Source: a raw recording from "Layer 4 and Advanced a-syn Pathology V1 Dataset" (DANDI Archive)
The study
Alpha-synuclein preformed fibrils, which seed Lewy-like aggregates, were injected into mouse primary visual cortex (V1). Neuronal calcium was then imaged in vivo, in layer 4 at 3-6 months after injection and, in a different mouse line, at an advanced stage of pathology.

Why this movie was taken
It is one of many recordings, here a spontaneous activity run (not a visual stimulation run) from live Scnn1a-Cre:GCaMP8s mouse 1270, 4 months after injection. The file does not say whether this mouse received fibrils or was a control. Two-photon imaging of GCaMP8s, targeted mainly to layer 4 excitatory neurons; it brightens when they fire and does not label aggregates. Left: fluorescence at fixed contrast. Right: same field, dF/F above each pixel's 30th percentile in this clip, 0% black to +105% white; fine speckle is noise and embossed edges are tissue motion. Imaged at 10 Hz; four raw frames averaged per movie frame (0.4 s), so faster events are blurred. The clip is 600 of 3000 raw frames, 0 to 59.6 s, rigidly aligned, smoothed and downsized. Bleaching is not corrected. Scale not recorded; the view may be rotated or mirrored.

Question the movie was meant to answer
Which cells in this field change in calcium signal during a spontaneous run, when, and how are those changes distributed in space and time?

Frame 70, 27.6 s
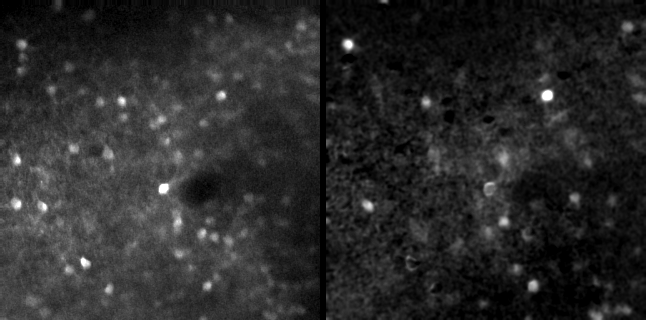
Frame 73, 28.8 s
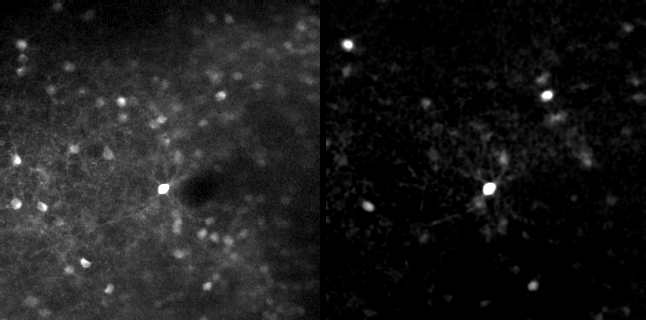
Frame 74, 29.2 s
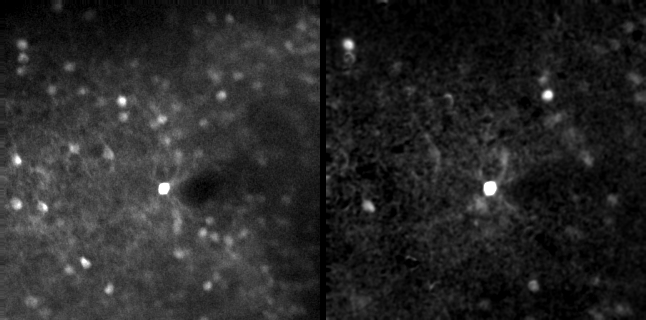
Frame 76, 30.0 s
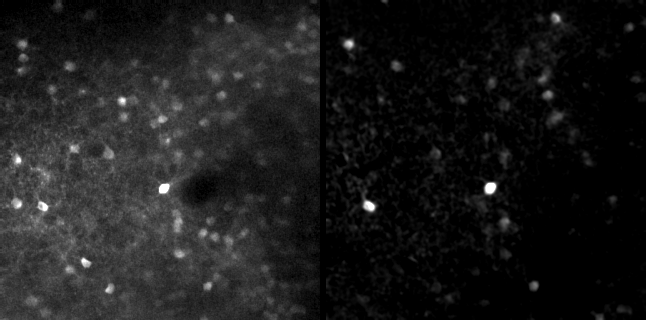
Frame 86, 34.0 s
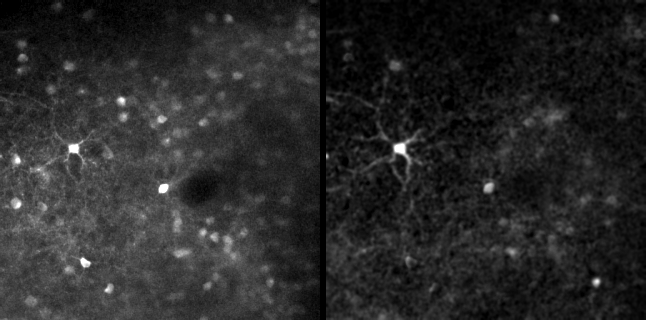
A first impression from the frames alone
A neuron bright at rest holds a saturated response for about 5 s, then keeps a faint tail for up to about 10 s. Seen: the soma shows a rim at 27.6 s, is saturated by 28.4 s, stays high to about 33 s and falls to an intermediate level at 34.0-35.6 s. It is still faintly above its surroundings at 37.2, 38.8, 40.8, 42.4 and 44.0 s, including at 42.4 s when the neuropil is dark. Other neurons, such as the round edge cell at 42.8-43.6 s and the central pair's upper cell after 56.8 s, fall within about one to two seconds. Known: GCaMP8s normally decays much faster than this tail. Inference: firing may have tapered slowly, calcium clearance may be slow, or high sensor expression may buffer calcium. High resting brightness with a prolonged response is what a calcium-handling difference would look like, but treatment is unknown and aggregates are unlabelled.

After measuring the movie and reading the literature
A bright neuron's long glow is not rare
One very bright cell beside a blood vessel glowed strongly for about six seconds and faded over several more, more slowly than after its one smaller event, but 110 of 473 active cells in five other recordings stayed bright at least as long, and the movie cannot show whether firing, the sensor or calcium removal set the pace.

The movie cannot say why this neuron's glow fades slowly: spikes, nuclear sensor, aggregates and treatment were not measured. It can say that the long response is real and not rare.

The soma beside the vessel rises from 26.4 s, clips the dF/F display at 28.8-29.6 s and stays above half peak for 6.0-7.2 s. The flat top is display clipping; the left panel saturates even at rest. Four-frame averaging may merge events.

My first reading saw a dip and a second burst at 32-33 s. Whole-field brightness falls at the same moment, and correcting for it leaves a near-monotonic decline: 82, 93, 84, 78, 76, 69 and 47% from 31.6 to 34.0 s. Separate bursts are therefore not shown in the main event. A weak residue of 9-17% follows, with bumps at 40.0 and 42.8 s, reaching zero at 45.2 s. It survives ring subtraction, but an unclipped annulus around the soma shows little of it at 37-39 s, and the flicker may be focus, which cannot be tested.

The large event decays with tau 2.2-2.7 s, against 0.8-1.0 s for the one smaller event. So slowness is not constant in this cell, on one event of each kind. A longer taper in firing would do this; so would a sensor that slows with use, load-dependent clearance, or a slow nuclear component.

Is it exceptional? After flicker correction, 9 of 48 other active cells in this field and 110 of 473 in five other movies stay above half peak as long. Other measures rank it higher in its own field: 2 of 34 others match it with ring subtraction, and 1 of 20 on late tail, against 77 of 379 and 28 of 144 elsewhere. Long runs elsewhere may be long firing, so this shows that such traces are common, not that clearance is normal. Resting brightness does not predict decay here, although resting contrast does in the stimulation run.

A tapering burst, perhaps with use-dependent sensor slowing, is the best account at about 65%. Such slowing is published for jGCaMP8f; extending it to 8s is inference. Nuclear filling is the main rival, but the rim-centre evidence weakens after correction. Synuclein-related handling is about 3%: a fibril-seeding study found unaltered kinetics. No source paper was found; the record is silent.

What is left as new is one jGCaMP8s cell with two unequal events. The unclipped 10 Hz trace over all 3000 frames would test decay against event size.

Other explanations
1. Nucleus-filled, overexpressing neuron with slow nuclear signal, about 20%. For: very bright compact soma; residual 13-19% plateau; nucleus-filled GCaMP6m neurons have wider transients (PMC9699699). Against or weak: the rim lead at 27.6 s is only 50 against 46%, and the rim fall at 31.2 s shrinks from 23 to 48% after correction; rim and centre tau are close, 2.0 and 2.5 s; brightness does not predict decay in this movie (rho 0.06). Nuclear fill cannot be seen because the left panel saturates.
2. Slow calcium clearance for any cell-specific reason, about 8%, of which synuclein-related about 3%. For: slow monotonic decline after the large event. Against: one smaller event decays in 0.8-1.0 s, though n = 1 and clearance could be load-dependent; fibril seeding left kinetics unaltered in PMC8643497. Treatment and aggregates are unknown.
3. Flicker, focus or neuropil making the faint tail only, about 7%. For: field median swings from -17 to +16%, quiet cells follow with slope 0.87, the annulus shows no clear tail. Against: tail survives ring subtraction and three flicker corrections. Correction itself may remove true synchronous neuropil activity.

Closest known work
Nearest: PMC12045362, opened, passages read. Same: fluorescence decay lengthens after sustained activity. Differs: jGCaMP8f, kinetics measured in slice boutons with known spikes. Left as new here: one jGCaMP8s cell in vivo with a larger, slower event and a smaller, faster one, spikes unknown; no new mechanism.
PMC9699699, opened, passages: nucleus-filled GCaMP6m neurons in vivo have wider transients and slower on/off rates; nuclear filling is untested here.
PMC8643497, opened, passages: striatal fibril seeding, unaltered decay of isolated cortical transients; cites Reznichenko 2012 for slower decay in a transgenic overexpressor (PMC3491088, tried, not open).
PMC10060165, opened, passages: jGCaMP8s half-decay about 200 ms in mouse brain, and saturation at fewer spikes in bursts than jGCaMP7.

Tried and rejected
Second burst at 32-33 s: claimed first from uncorrected values (62 to 94%), withdrawn; corrected values run 82, 93, 84, 78, 76.
Tail at baseline at 38.4 s: withdrawn; corrected 10%, neighbours 9 and 17.
Single smooth exponential over 33.2-47.6 s: squared error 3197 against 1358 for two; the slow 29 s constant exceeds the fit window and is not trusted.
Matched-level decay: fits from 34.8 s give 1.5-2.1 s and from 35.6 s 1.9-2.8 s, so starting lower does not make the large event's decay equal to the small one's.
Brightness predicts decay: rho 0.06, p 0.71 in the main movie; resting contrast gave rho 0.36, p 0.0004 in the stimulation run, which goes against my reading for that run, though stimulus timing is unknown. Tail against brightness there: rho 0.33, p 0.05.
Late tail: 2 of 21 cells in the main movie including this one, 28 of 144 elsewhere, in cells without a later large event.
Processing: clipping at 105% flattens the top and inflates time above half peak; four-frame averaging merges events; the floor at zero and the 30th-percentile baseline of a 60 s excerpt set the tail height; alignment is rigid only. These could make the 'held' plateau, not the fall after 33 s.

